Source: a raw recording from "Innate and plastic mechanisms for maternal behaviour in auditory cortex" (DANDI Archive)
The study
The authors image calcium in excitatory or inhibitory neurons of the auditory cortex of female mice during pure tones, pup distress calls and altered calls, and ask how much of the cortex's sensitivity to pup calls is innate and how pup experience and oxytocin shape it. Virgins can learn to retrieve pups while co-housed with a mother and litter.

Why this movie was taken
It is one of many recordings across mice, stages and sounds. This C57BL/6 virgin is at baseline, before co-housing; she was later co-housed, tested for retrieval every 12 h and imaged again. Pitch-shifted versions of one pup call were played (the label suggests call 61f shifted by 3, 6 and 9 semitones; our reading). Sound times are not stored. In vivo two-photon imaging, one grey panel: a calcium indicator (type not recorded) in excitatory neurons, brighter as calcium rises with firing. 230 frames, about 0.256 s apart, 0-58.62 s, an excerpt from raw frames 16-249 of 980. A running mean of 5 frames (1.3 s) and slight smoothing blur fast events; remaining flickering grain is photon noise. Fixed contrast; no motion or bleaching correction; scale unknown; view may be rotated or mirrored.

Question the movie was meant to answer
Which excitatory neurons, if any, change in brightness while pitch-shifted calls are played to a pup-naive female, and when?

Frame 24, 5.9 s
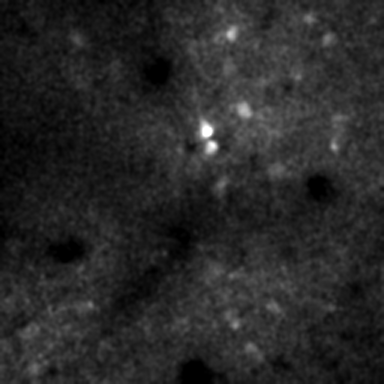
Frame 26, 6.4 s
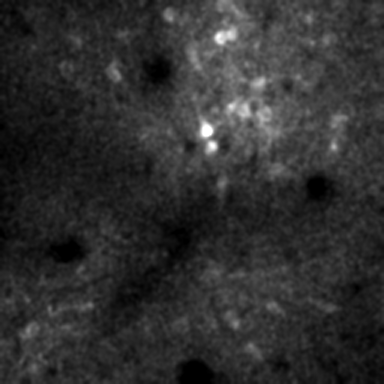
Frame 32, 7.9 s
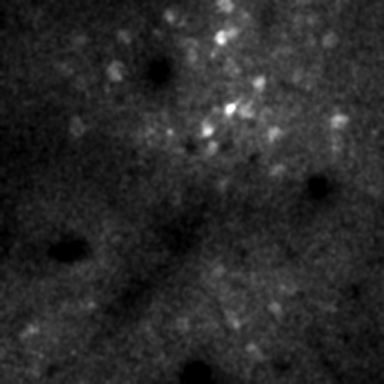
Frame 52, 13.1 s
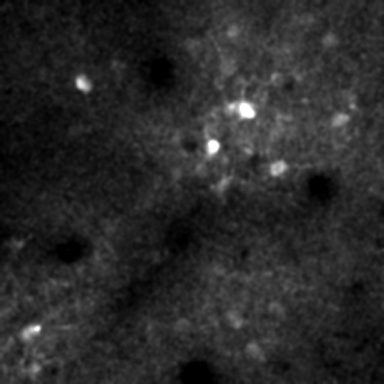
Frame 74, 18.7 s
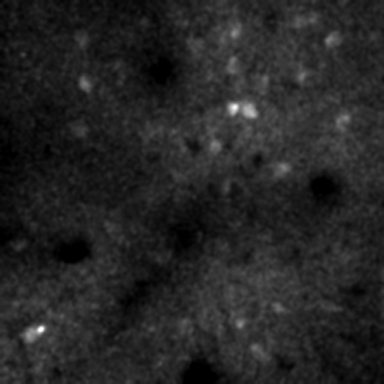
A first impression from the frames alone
Recruited cells, not just event size, may repeat every third event, as if three pitch versions were cycled. Seen: the six shared events fall into three pairs that resemble each other, each pair about 30.7 s apart. At 27.4 and 58.1 s the cell above the right-hand vessel climbs strongly, together with the touching cell and the oblique-capillary cell. At 6.9 and 37.6 s that vessel cell rises little, while an elongated body beside the upper vessel stands out. At 17.2 and 47.9 s the haze is weak and the touching cell is almost the only soma clearly driven. The notes described the repeat in amplitude; the repeat in membership is an extra hint. Inference: the file label lists three shifts (6, 3 and 9 semitones), so a fixed three-item order would give exactly this, with excitatory cells already separating pitch versions in a naive female. Caution: only two rounds are seen, the vessel cell was already raised before 37.6 s, and depth shifts can change which cells are sharp.

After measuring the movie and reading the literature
Response size, not cell choice, repeats every third
Pooled over 23 responses in four clips from three female mice, the size of the auditory cortex's response to a sound every ten seconds follows a cycle of three, as a fixed playlist of three sounds would give, but the idea that different neurons join each of the three did not beat chance in the movie that suggested it.

Two decisive tests cannot be run: aligning events to a stimulus log, and testing all 980 frames. What can be run goes against the title claim. If different cells joined each sound version, many cells in the four strong events should split by lag-three pairs. In the main movie 8 of 31 do, or 12 of 31 after correction for event size, where chance gives about 10. The most similar pair of event maps is 1 and 3, not a lag-three pair.

Of the four cells the reader named, the vessel cell favours events 3 and 6 and the elongated cell events 1 and 4, as noted. But the vessel cell also rises clearly at 6.9 s, the oblique-capillary cell joins all six events and peaks at 37.6 s, and the touching cell joins all six. Across pitch clips, similarity peaks at lag three, but the answer depends on how size is removed: p=0.009 with proportional scaling, p=0.39 with per-cell regression. Since size and sound version are confounded, membership is undecided, and I think it less likely than not.

Size is different. Shared events start every 40 raw frames, with vessel lumens staying dark. No single clip proves a cycle (exact p 0.067-0.20). Pooled over 23 events in four clips from three mice, event number modulo three explains 65% of the size variation (p<=0.001), and cycles of two, four and five little. Class 0 beats class 2 in 14 of 14 within-clip comparisons and class 1 in 12 of 16. The result survives without the movie that suggested it (p=0.004) and in the two other mice alone (p=0.011). The full ranking is not conserved: NV37 reverses the two weaker classes. A tempo clip shows a similar pattern in five events, so one clip alone would mislead.

Processing matters little here. A five-frame mean (three in two of the pitch clips) blurs onset by about a second and cannot make a 30 s cycle; registration and three windows and masks give the same result. The mean does mix decay of earlier events into weak ones, as after 13.6 s. Excerpting does matter: about two rounds per clip, with NV60's first event cut; setting it to the clip's maximum still leaves p=0.003. One plane cannot exclude depth shifts for single cells.

Seen: a pooled size cycle of three. Inferred: a fixed playlist of three pitch shifts. Untested: which shift is which, and any code by cell identity. The nearest paper I opened shows largely separate cells for different high-frequency sounds in young mice. The source paper was unavailable. What is left as new is practical: the missing sound order may be readable from response size.

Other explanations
1. Membership seems to differ only because event size, ongoing firing and trial-to-trial variation differ (about 70% for the membership claim). FOR: 8 or 12 of 31 cells against chance 10.3; per-cell size regression leaves pooled p=0.39; raised baselines before event 4 (vessel cell 691) and event 2 (touching cell 533). AGAINST: with proportional scaling removed, pooled lag-3 excess 0.17, p=0.009; vessel and elongated cells have opposite preferences; NV43's later clip gives 12 of 25 cells raw (10 of 25 normalised) against 8.3. These tests treat different selections and none is decisive.
2. Random order or one sound, with chance alternation (about 12%). AGAINST: pooled p=0.004 without the movie that gave the idea. FOR: no clip significant alone; similar run in a tempo clip.
3. Slow ~30 s arousal rhythm (about 4%). AGAINST: a shared phase relative to recording start in 3 mice.
4. Four-item cycle including the unshifted call (about 4%). AGAINST: period-4 eta2 0.11, p=0.58.
5. Drift or focus: a contributor to single-cell differences (about 20%), not to the haze cycle; out-of-plane movement was not measured.

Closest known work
Nearest opened: PMC11538960 (passages): mouse L2/3 two-photon imaging, P12-P21; most cells respond to one stimulus, and USV syllables, 64-90 kHz tones and sweeps drive largely non-overlapping cells. Same: neighbouring cells separate high-frequency sounds. Differs: age, stimuli, no pitch-shifted pup call. 
PMC4073926 (opened, passages): awake rat A1 units are selective among USVs and respond more to original than to temporally transformed ones. Differs: male rats, electrodes, tempo and reversal.
PMC8387235 (opened, passages): responses to pup calls grow in co-housed virgins; no pitch series in the passages seen.
PMC7275866, PMC5830453 (abstracts only; not opened): tuning to subtle frequency-trajectory variations; sparse heterogeneous USV responses.
PMC7677212: could not be opened.
Left as new: only the apparent three-item order recoverable from response size in these unlogged recordings; the biology is expected.

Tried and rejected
Raw lag-3 pattern correlation as membership evidence (pooled p=0.001): inherits size. Ranks among 15 pairings: best possible p is 1/15. Per-cell pair-separation counts: main 8 or 12 of 31, NV43 later 12 or 10 of 25 (chance 8.3), NV60 9 or 7 of 21 (chance 7); not consistent. Matching cells between NV43 sessions: different depth. Tempo clips as negative controls: not clean. My first draft said the size ranking was conserved across mice: withdrawn, since NV37's class means are 227, 47, 89.
Tests still needed and not runnable here: all 980 frames per recording (about eight rounds), the stimulus log, unaveraged frames, and a measure of depth shift.

